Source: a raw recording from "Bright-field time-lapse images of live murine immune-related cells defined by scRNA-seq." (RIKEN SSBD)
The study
Single live mouse cells were filmed without labels, then isolated by an automated cell picker and profiled by single-cell RNA sequencing, which gave each cell its type. One set covers three cell lines (T cell, leukemia, hematopoietic progenitor); the other covers primary blood CD4+ T, CD8+ T and B cells.

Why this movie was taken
It is one of many recordings in a collection pairing each cell's bright-field appearance over time with its sequenced type; it was not chosen for any event. It shows one cell typed as the T cell line, from plate 2, apparently imaged in a mixture of the three lines (inferred from the file name). Nikon Ti2-E, 20x objective, transmitted light, one focal plane; grey level is optical contrast and depends on focus, not a reporter. 30 frames, 1 min apart, 0 to 29 min. The field is 32 x 32 µm, enlarged 4x from 100 x 100 pixels (0.08 µm per pixel as shown), so fine detail is limited. The crop appears re-centred on the cell (inferred), so travel cannot be read. No treatment is recorded; medium, temperature and substrate are unknown.

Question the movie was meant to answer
What do the outline, size and internal texture of this cell look like over 29 min, and do they change?

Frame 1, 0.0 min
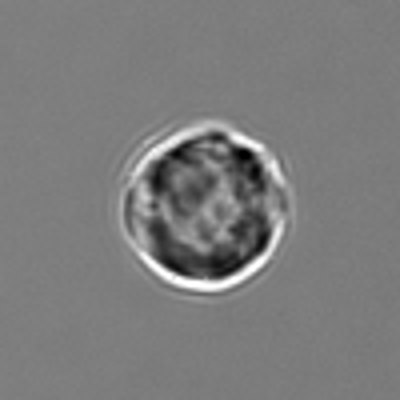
This is a single cell of a mouse T cell line, a lymphoid cell that proliferates in culture. Such cells are typically round in suspension: cortical actin and myosin under the plasma membrane keep the surface taut, and a large nucleus leaves only a thin shell of cytoplasm for mitochondria, ribosomes and vesicles. T cells can also break this symmetry within minutes, by pushing out actin-driven protrusions or by blebbing where the membrane lifts off the cortex. With no label and no recorded treatment, the recording asks how much outline, size and texture vary on their own in a cell whose identity comes from later sequencing.

At the start the cell is rounded and about 13 µm across, large for a resting lymphocyte but plausible for a cycling line. Its continuous, sharp edge and dense, structured interior suggest an intact membrane, with no sign of swelling or collapse. The surface is not perfectly smooth: it is slightly angular, and on two opposite flanks a shallow, paler bulge lies outside the darker body, probably organelle-poor cytoplasm in low blebs or short protrusions. The mottled centre is probably the nucleus, and its darker patches could be nucleoli or overlying organelles; neither can be resolved here. No cleavage furrow is visible.

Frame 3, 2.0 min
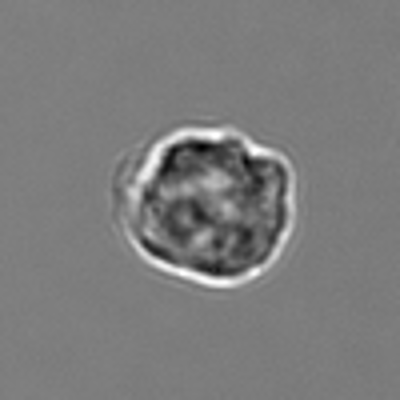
The cell is actively reshaping its surface, going from rounded to lobed within two minutes. At 1 min the outline is still a blunt polygon; by 2 min a broad lobe a few micrometres wide stands out on one flank, set off by a sharp notch. Its width stays near 13 µm, so the cell is probably redistributing cytoplasm rather than swelling. Uneven actomyosin tension could do this, with the cortex pulling in at the notch while cytoplasm pushes out where it is weaker or where actin polymerises. The lobe holds textured material, which fits an actin-supported protrusion or a bleb already filled with cytoplasm better than a fresh, clear bleb; its cortex is not visible.

On the opposite flank, a faint extra contour outside the main edge suggests a thin or out-of-focus protrusion. The interior pattern has also rearranged, through organelle movement, a focus change or rolling of the cell, and rolling could have brought an existing lobe into profile. The notch is one-sided, which argues against a cleavage furrow.

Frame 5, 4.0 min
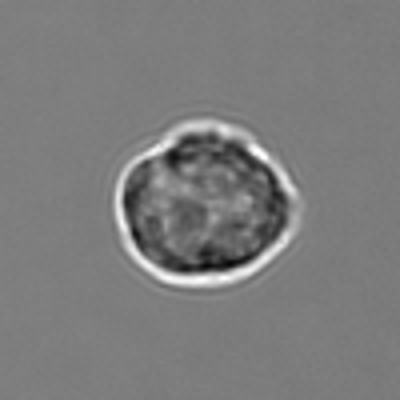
The cell keeps shifting where it pushes outward, and a new protrusion on the flank opposite the earlier lobe appears to be taken up into the main body. By 3 min the earlier notch has nearly flattened, while the opposite flank carries a paler, irregular extension about 3-4 µm deep with granules or small folds. This supports the faint contour at 2 min having been the start of a real protrusion. By 4 min a smooth, continuous edge encloses that flank and darker, textured material fills it, so cytoplasm probably flowed in as the cortex tightened around it, rather than the protrusion simply pulling back.

Ruffling driven by actin polymerisation, or a cluster of blebs that rebuilt their cortex, could produce this within a minute or two; rolling or a focus shift could contribute. A low dome now rises on an adjacent side. The profile is slightly wider, probably through spreading or reorientation, since volume cannot be read from one plane.

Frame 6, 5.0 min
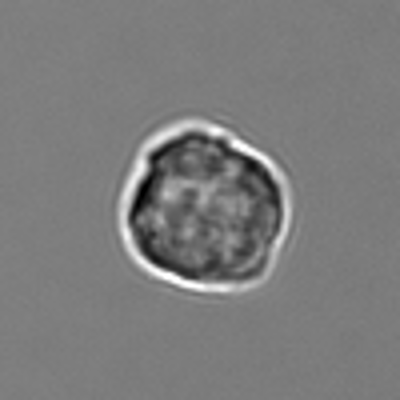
The cell draws in its long axis while the bulging surface shifts, so its profile goes from about 15 by 13.5 µm to nearly 14 µm each way. The blunt corner on one flank flattens, and the neighbouring dome becomes a broader, angular cap with a notch at one margin. Textured cytoplasm now fills the cap, which suggests that organelles followed the membrane outward and that a cortex is holding its shape.

A new low bulge has formed on the far side of the cell from the cap. Inside it, a thin curved line runs parallel to the edge, about 1-2 µm deep. This is what a bleb would look like if membrane lifted away and left the old cortex or the organelle boundary behind, but a membrane fold above or below the focal plane could look the same. Rolling may account for part of the shift, since the interior pattern has changed too. The similar overall size and intact edge argue against swelling or rupture.

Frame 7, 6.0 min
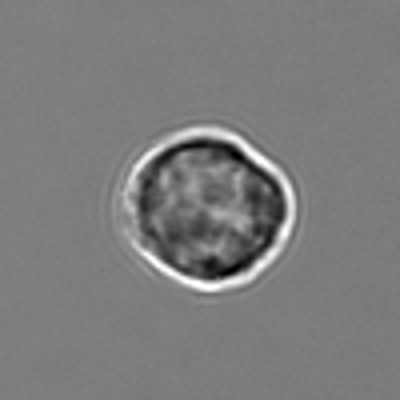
The cell smooths most of its surface while apparently starting a new protrusion elsewhere, so its shape change is turning over around the perimeter rather than building in one direction. The angular cap has relaxed into a rounded contour and the sharp notch at its margin is gone, leaving only a shallow dip on the cap's other shoulder. The low bulge with the inner curved line has also flattened, and a dark, continuous edge now borders that side. Loss of the bulge and line within a minute fits a bleb whose cortex re-formed and pulled it in, though a fold leaving focus is still possible.

On the flank below the lost notch, a pale, irregular fringe about 1-1.5 µm deep now lies outside the dark body, with a weak outer edge. It is probably a thin ruffle or small blebs with few organelles. The interior has rearranged again, so rolling may have brought this region into profile. There is still no directional front that would suggest stable polarity.

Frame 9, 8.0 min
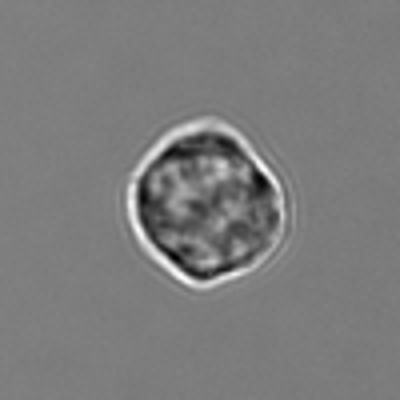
The cell resolves one protrusion and raises another elsewhere within two minutes, so its cortex keeps remodelling without settling on a front. The fringe seen at 6 min becomes, by 7 min, a sharper pale crescent outside a dark band, with small granules or folds at its lower end. By 8 min a smooth, continuous edge borders that flank, which suggests that the protrusion was retracted or absorbed, although rolling could also have hidden it.

At 7 min the dip on the opposite shoulder steepens into a step, and a pale crescent lies just inside the neighbouring edge. By 8 min the step has flattened, and that flank has a weaker, granular margin, perhaps a new ruffle or tilted membrane. Beside it the cell has pushed up a blunt cap, where a dark band about 1.5 µm deep separates the mottled centre from the membrane, probably cytoplasm gathered beyond the nucleus.

The profile narrows from about 13.5 to 12.5 µm and gains little or nothing across that axis, so the projected area falls by roughly a tenth. The cell may have drawn itself up taller, turned a narrower face to the objective, or shifted in focus; one plane cannot show whether it lost volume.

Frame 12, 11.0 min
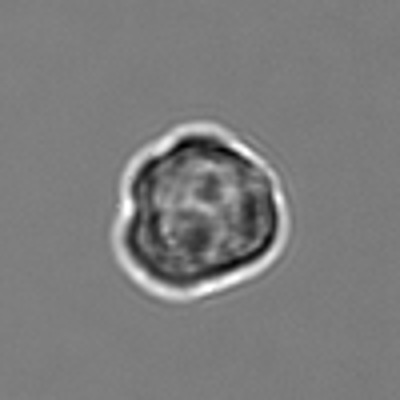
The cell keeps one protrusion in place while making and erasing others around it. Since 8 min the cap has narrowed into a small dome with a stepped shoulder, yet it remains at 11 min, longer than any earlier bulge I could follow, so a short-lived local bias is possible. Its striped base at 9 min has largely gone by 10 min, probably as cytoplasm filled in behind the membrane. The weak, granular flank firms up by 9 min; a sharp step nearby at 10 min is gone a minute later.

By 11 min the opposite flank has changed from smooth to notched, with a broad lobe beside the notch. The dome keeping its place while the notch forms favours local cortical reshaping over a simple turn of the whole cell. The interior cannot settle this: its dark patches match from one minute to the next no better than chance, so they are not landmarks. A dark line about 2 µm inside the edge on both flanks is probably the nuclear margin or displaced organelles. The profile is wider and regains the area lost by 8 min, but a thicker halo suggests a focus shift, so this need not be swelling.

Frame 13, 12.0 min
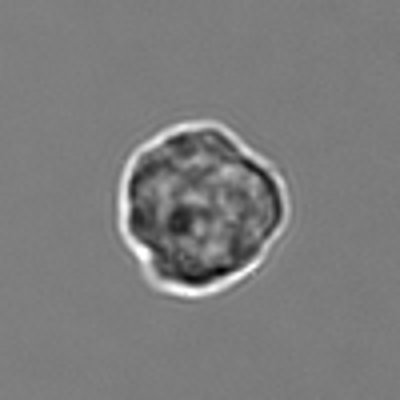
The cell continues to shift its surface contractions: the notch that faced the lobe at 11 min has flattened, and a new or displaced indentation sits about 4 µm further round the same flank, leaving a narrower lobe beside it. A furrow of cortical actomyosin moving along the membrane could do this, as could one site relaxing while another tightens; one-minute sampling cannot separate them. In-plane rotation of the whole cell fits poorly, because the dome does not turn with the notch, but tumbling remains possible.

The persistent dome has broadened into a blunt cap, its stepped shoulder nearly gone. Textured material now lies where a dark band filled it, which probably means cytoplasm has moved in, although focus also changed.

The halo is thinner and the profile remains about 13 by 14 µm, giving no evidence of swelling. The inner lines on both flanks have faded, which weakens their reading as a stable nuclear margin; displaced organelles or focus-dependent folds are equally plausible.

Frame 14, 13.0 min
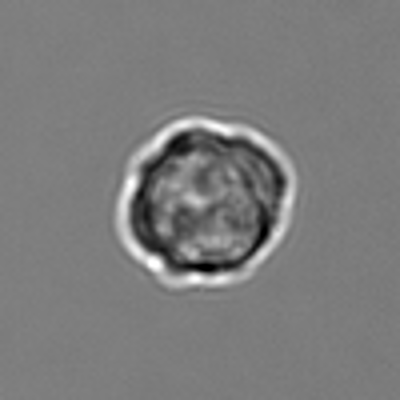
The cell pushes out the flank beside its persistent cap while pulling in the lobe on the far side, so cytoplasm is probably being shifted around the nucleus rather than added. The formerly flattened shoulder is now a broad bulge, with fine curved lines in its outer 2-3 µm. Stacked lines like these could be membrane folds, but they run parallel to the edge about 1 µm apart, much like the optical rings outside it, so defocus alone may explain them and they are weak evidence of cortex left behind by blebbing. The cap itself persists, now set off by a dip on each side. Across the cell, the notch has become shallower and moved slightly further toward the shortened lobe, which fits a moving or relaxing contraction.

The mottled centre now stands out as a rounded body about 9-10 µm across, with a darker rim of cytoplasm on both flanks. This partly restores the nuclear-margin reading that I weakened at 12 min, although a thicker halo points to a focus shift that may also explain the fading of the central dark patch. Overall size is nearly unchanged.

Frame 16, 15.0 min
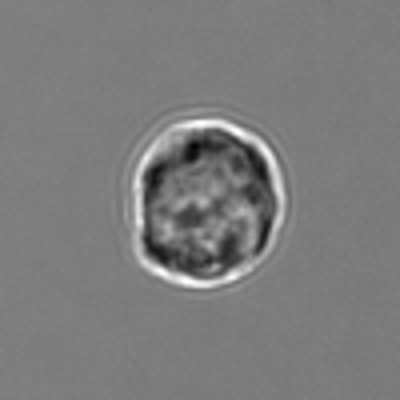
The cell rounds up almost completely, then reshapes again within a minute. By 14 min the cap, its neighbouring bulge and the opposite notch have merged into a nearly circular contour, leaving only a small step with a faint outer fringe beside the former bulge. Cortical tension probably evened out for a moment, ending the cap's run as the longest-lasting protrusion. Curved lines now fill a 2-3 µm layer on the cap side, with the mottled centre displaced away from it; cytoplasm or folded membrane may have gathered there, although part of the pattern may be optical fringing of the edge.

By 15 min a smooth-edged, pale pocket about 1.5-2 µm deep lies next to the former cap, between dark patches. It does not bulge: the edge there lies slightly inside its position a minute earlier, while the dense cytoplasm behind it has drawn back by about 1 µm. The pocket is therefore more likely organelle-poor cytoplasm, or a gap left as the dense body pulled away or turned, than a bleb inflating outward.

The profile narrows from about 14 to 12 µm, but the thinner halo and reorganised interior suggest that refocusing or rolling contributed, so volume loss cannot be inferred.

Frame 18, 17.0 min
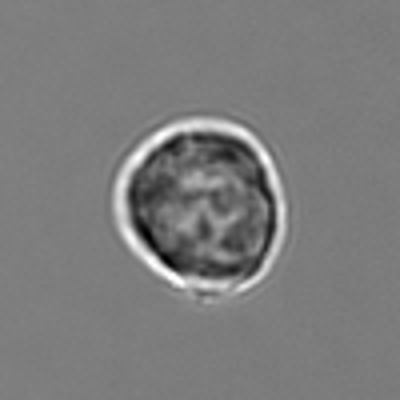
The cell refills its pale pocket while it contracts and relaxes elsewhere. At 16 min granules occupy the pocket and its edge is back close to the 14 min contour; by 17 min it is mottled like the rest of the cytoplasm behind a dark, continuous edge. Dense cytoplasm returning to a margin it had left explains this without a bleb. A bleb remains possible, since in other cells blebs expand in about 10-30 s and are retracted over 1-2 min [PMC4632591], too fast for this sampling to catch the expansion; but such a bleb should have bulged, and this pocket was not seen to.

Also at 16 min, the cell pinches at a notch beside the former pocket's flank and dips more shallowly on the opposite side. Both nearly flatten by 17 min, which fits passing cortical contraction rather than a cleavage furrow.

On the side away from the pocket, the membrane becomes weak and granular over several micrometres at 16 min; by 17 min only a fringe about 1 µm deep remains outside a re-formed edge, probably a subsiding ruffle or small blebs. The profile returns to nearly 14 µm, but the thicker halo means this need not be swelling.

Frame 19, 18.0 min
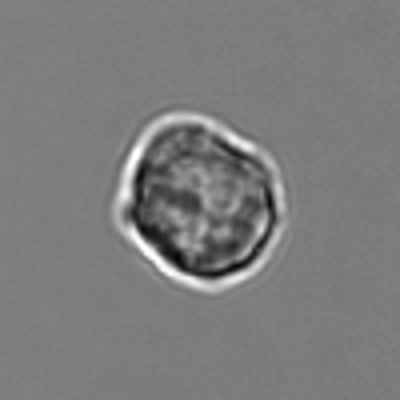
The cell redistributes its contractions again, pulling in one flank and pushing out a broad lobe beside it. The rounded contour at 17 min now has a shallow concave stretch a few micrometres long, bordered by a dark edge. The neighbouring lobe is textured and lies opposite the former fringe, with a dark arc about 2-2.5 µm inside its edge. Cortical tightening at the concavity probably drives cytoplasm into the lobe, and the arc could be the nuclear margin, displaced organelles or an older cortex.

The fringe has disappeared behind a continuous edge, supporting the 17 min view that it was subsiding. Meanwhile a small nub about 1 µm high has appeared on the flank between the lobe and the fringe site, outside an unbroken dark line. It could be a small bleb or a ruffle seen edge-on.

The overall span changes little, giving no evidence of swelling. The interior pattern differs and the halo is thinner, so rolling or refocusing may contribute.

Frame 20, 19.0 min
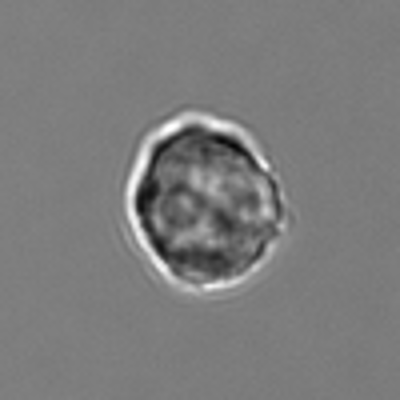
The cell relaxes the contraction seen a minute ago and takes its lobe back into the main body, while the opposite side becomes the restless part of the surface. The concave stretch is now convex behind a dark, continuous edge, and the lobe is reduced to a blunt point with a shallow dip on each side. Lobe and concavity fading together fits the idea that local cortical tension had squeezed cytoplasm into the lobe.

The small nub has vanished beneath a smooth border, as expected if a tiny bleb or ruffle was retracted, though it may have left focus. Across the cell, the flank bears a low bulge with a thin margin and a pale strip about 1 µm deep, ending at a small granular tip where the dark edge breaks. This is probably a new ruffle or small bleb.

The inner arc is gone, so it was probably not a fixed nuclear margin; the rearranged interior means rolling may contribute. Length is nearly unchanged and width slightly less, with no sign of swelling.

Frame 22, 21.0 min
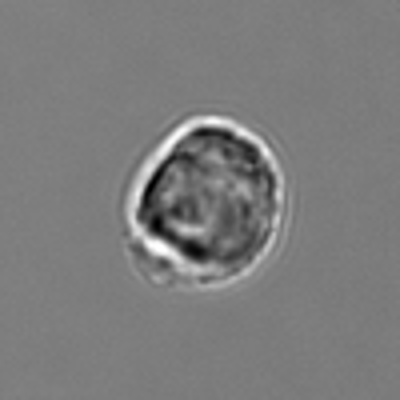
The cell resolves its restless flank and, within a minute, draws its dense body away from another side, leaving a thin fringe there. By 20 min the bulge and granular tip seen at 19 min have subsided into a weak, slightly indented margin, while a small lobe is pinched out beside it; by 21 min that lobe has merged into a rounded contour.

Across the cell, the flank that was smooth at 20 min now carries a pale, granular fringe roughly 3 µm deep and 7-8 µm long, outside a straight, dark edge. That edge lies about 1-2 µm inside its earlier position, whereas the outer margin of the fringe passes the old outline by less than about 1 µm. Most of the fringe therefore occupies ground the body held a minute before. Local cortical tightening could have squeezed organelles inward and left an organelle-poor sheet or small blebs, with only a little fresh protrusion by a ruffle; rolling could also have exposed such a sheet. A dark hook near this site at 20 min may have been the first fold.

The fringe resembles the extension at 3 min, but there the outline itself moved outward. The overall span barely changes, so there is no sign of swelling.

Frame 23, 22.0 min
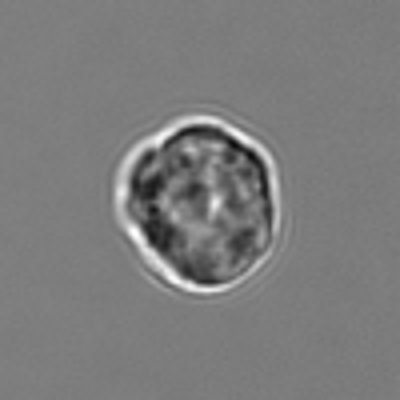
The cell clears its thin fringe within a minute and pushes out a broad lobe on the neighbouring flank. The fringe seen at 21 min has gone behind a straight, continuous edge, which settles between the drawn-in body edge of 21 min and the outline of 20 min. Its outermost corner appears to have been pulled back, while textured cytoplasm now reaches the border at its other end, so retraction and filling probably both contributed. This is faster than the clearance of the fringe at 6 to 8 min, and a ruffle folding back or a bleb regaining its cortex could do it; rolling could also have hidden it.

The formerly straight flank beside it now bulges by about 1.5 µm over 6-7 µm, with a notch at its far margin. Dark patches and a pale streak in this lobe suggest that organelles have already entered, perhaps squeezed there as the cortex tightened at the notch and along the straightened flank. The interior has rearranged, so reorientation remains possible. The profile is slightly wider but its length barely changes, giving no clear evidence of swelling.

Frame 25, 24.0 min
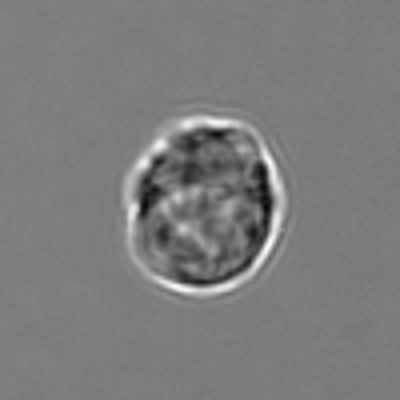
The cell loosens one of its widest stretches of margin yet and firms it up within a minute, while its left-over lobe is pinched and absorbed. By 23 min the end that was smooth at 22 min has a weak, scalloped, granular margin about 2 µm deep and 9 µm long, probably a ruffle or a row of small blebs. The outer margin advances only about 0.5 µm, so most of the fringe comes from dense cytoplasm withdrawing behind it rather than from a front being thrown out. By 24 min a smooth, continuous edge encloses that end close to its 22 min position, and a rounded, mottled mass fills it. Cytoplasm therefore probably returned to the margin as the cortex tightened, although rolling could also have hidden the fringe.

The 22 min lobe first narrows beside a new notch, then flattens to a small step. The adjoining flank becomes beaded at 24 min, perhaps the next ruffle. Dark patches now lie on opposite flanks beside the rounded mass, which may be the displaced nucleus; without paired indentations, they do not indicate cleavage. The profile, about 12.5 by 14 µm, shows no swelling.

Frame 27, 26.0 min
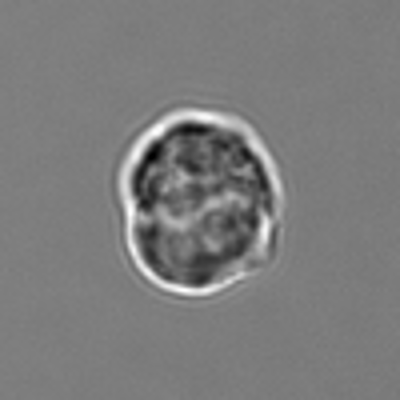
The cell fills out one flank while its dense body draws back from the other side and leaves a thin flap, so its activity still has no fixed front. The beaded flank at 24 min is smooth by 25 min, so if it was an early ruffle, it did not develop into a larger one. Beyond the step on that side, the cell has a flattened, granular pocket at 25 min, cut off from the body by a dark band. By 26 min it is rounded and filled behind a dark edge that has moved out by up to about 1 µm, consistent with cytoplasm entering as the cortex tightens, though rolling may contribute.

Across the cell, the smooth margin at 25 min gives way within a minute to a pale, pointed flap about 2 µm deep and 5-6 µm long. The body edge there lies 0.5-1 µm further in and the flap does not pass the old outline, so it is probably an organelle-poor sheet or small blebs left as the body pulled in. A pale band now crosses the interior from the shallow indentation to the flap's base, perhaps a nuclear cleft or membrane fold. With no matching inward furrow opposite, it is weak evidence for cleavage. The profile narrows from about 13.5 to 12.5 µm while lengthening, favouring redistribution or reorientation over swelling.

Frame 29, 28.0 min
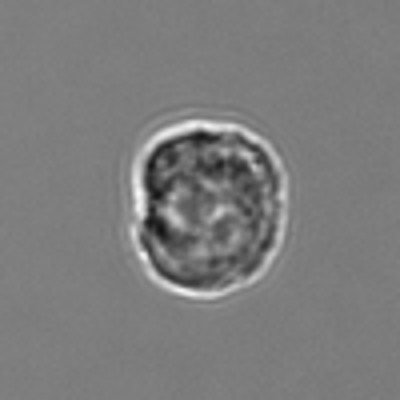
The cell takes back its flap within a minute and shifts its activity to the opposite flank, the same turnover seen at 21 to 22 min. By 27 min a smooth, continuous edge with dark material behind it borders the flap's former site. That edge stays where the body edge lay at 26 min, so the flap was probably pulled in rather than filled, though rolling could have hidden it. Across the cell, the shallow indentation has become a weak, granular gap in the margin, probably a small ruffle or bleb. By 28 min a firmer edge has closed over most of it, leaving a small notch backed by dense material and a smooth lobe alongside.

Pale curved bands now run about 1-2 µm inside the edge of this lobe and the opposite flank, perhaps folds, though optical fringes of the edge look similar.

The pale interior band has broken into short arcs and the notch has not deepened, further weakening cleavage. The cell lengthens slightly to a blunt point at 27 min, then shortens and rounds again, with no sign of swelling. Apart from these local changes, the overall outline and its long axis alter less than in most earlier intervals.

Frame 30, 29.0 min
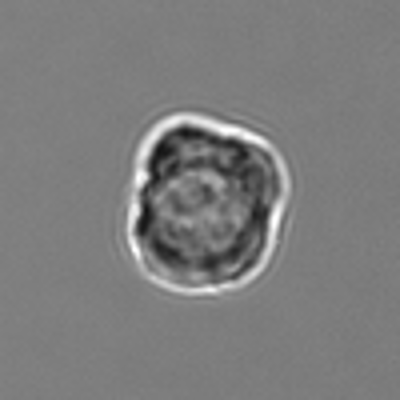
The cell ends the recording still remodelling its cortex, squeezing out a new rounded lobe between two tightened stretches of membrane. The nearly smooth flank at 28 min now bulges, with a shallow dip below it and a flattened slope above. Fine curved lines run 1-2 µm inside the lobe's edge, perhaps folds, though optical fringing of the edge could give the same lines. Across the cell, the small notch has filled out over dark material, and a new or displaced indentation sits about 3 µm further along.

The two flanks are now both indented, as cleavage would require, but the dips are shallow and offset, and a single rounded, mottled body 7-8 µm across spans the level between them. This body, probably the nucleus, is rimmed by dark cytoplasm and clearer than at 28 min, partly through a focus change.

At about 12.5 by 14.5 µm, the profile is essentially unchanged, and its long axis has pointed the same way since 26 min. Over 29 min this T cell kept a similar size and an apparently intact edge while local protrusions and indentations mostly turned over within minutes, without a lasting front or division.

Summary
This lymphoid cell keeps a similar projected size while its cortex and membrane keep reorganising. Probably, local actomyosin tightening indents the surface and drives cytoplasm into weaker regions, while actin-driven ruffles or blebs push out elsewhere; no label separates these mechanisms.

The cell went from rounded to lobed by 2 min. Pale, organelle-poor fringes appeared at 3, 6-7, 16-17, 21, 23 and 26 min, each replaced by a smooth, firm edge within one to two minutes, by filling, retraction or rolling out of view. At 3 min the outline itself moved outward and then filled. At 21, 23 and 26 min the dense body drew back by about 0.5-2 µm and the outer margin advanced by less than about 1 µm, so those fringes were mostly left behind rather than thrown out. One protrusion persisted from about 8 to 13 min, broadening from dome to cap, before the cell became almost circular at 14 min. A clear pocket at 15 min was refilled by 16-17 min without having bulged, so it is not good evidence for a bleb. Notches came and went without deepening into a cleavage furrow. From about 17 min the cell stayed mildly elongated, roughly 1.1 to 1, along a similar direction in most frames, and its last four outlines were among the most alike. It ended at 29 min with a new lobe and offset shallow dips, with no lasting front, division or rupture.

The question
The movie answers this partly. The outline clearly changes: the cell is rounded at 0 min, angular at 8 min, lobed at 22 min and indented on both flanks at 29 min, with fringes best seen at 3, 21 and 26 min. Projected size stays similar, mostly 12-14 µm by 13-15 µm. The area dips by about a tenth at 7-10 min, recovers by 11 min, and averages about 5% more in the last ten minutes than in the first ten; flattening, reorientation or focus could account for this, and true volume is not measurable in one plane. Internal texture remains mottled, but after one minute it usually matches little better than frames many minutes apart. The same loss of pattern occurs in two other cells of this T line and a leukaemia cell, so sampling, rolling and focus may explain much of it. The three T-line cells changed outline slightly more per minute than one leukaemia and one progenitor cell, far too few to call a difference between types.

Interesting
1. The cell repeatedly replaced pale fringes with firm edges (3-4, 21-22, 23-24 min). At 3-4 min this could be a bleb or ruffle that filled; later, dense cytoplasm left the margin and then returned or the margin was pulled in. I am fairly sure of the sequence, but not of the mechanism. Blebs in other cells expand in 10-30 s and retract over 1-2 min [PMC4632591], so imaging membrane and F-actin every few seconds, with and without Arp2/3 or myosin II inhibition, would be needed.

2. The cell sometimes changed distant flanks in the same minute, as when a lobe shortened while another bulged at 13 min. Across the whole movie, however, the sizes of local changes on opposite flanks were not correlated, so this movie gives no support for cortical coupling through pressure or tension. Three-dimensional imaging with fiducial surface beads and a myosin reporter would be a fairer test.

3. The cell kept one cap for about five minutes, then rounded up, and later held a mild long axis for more than ten minutes. Two other T-line cells showed no such steady axis late in their movies, but a leukaemia cell did. This could be weak polarity that failed to become a front without adhesion or chemokine; confidence is low. Tracking Cdc42 activity and the centrosome, with and without ICAM-1 or chemokine, would test whether such caps or axes become lasting fronts.

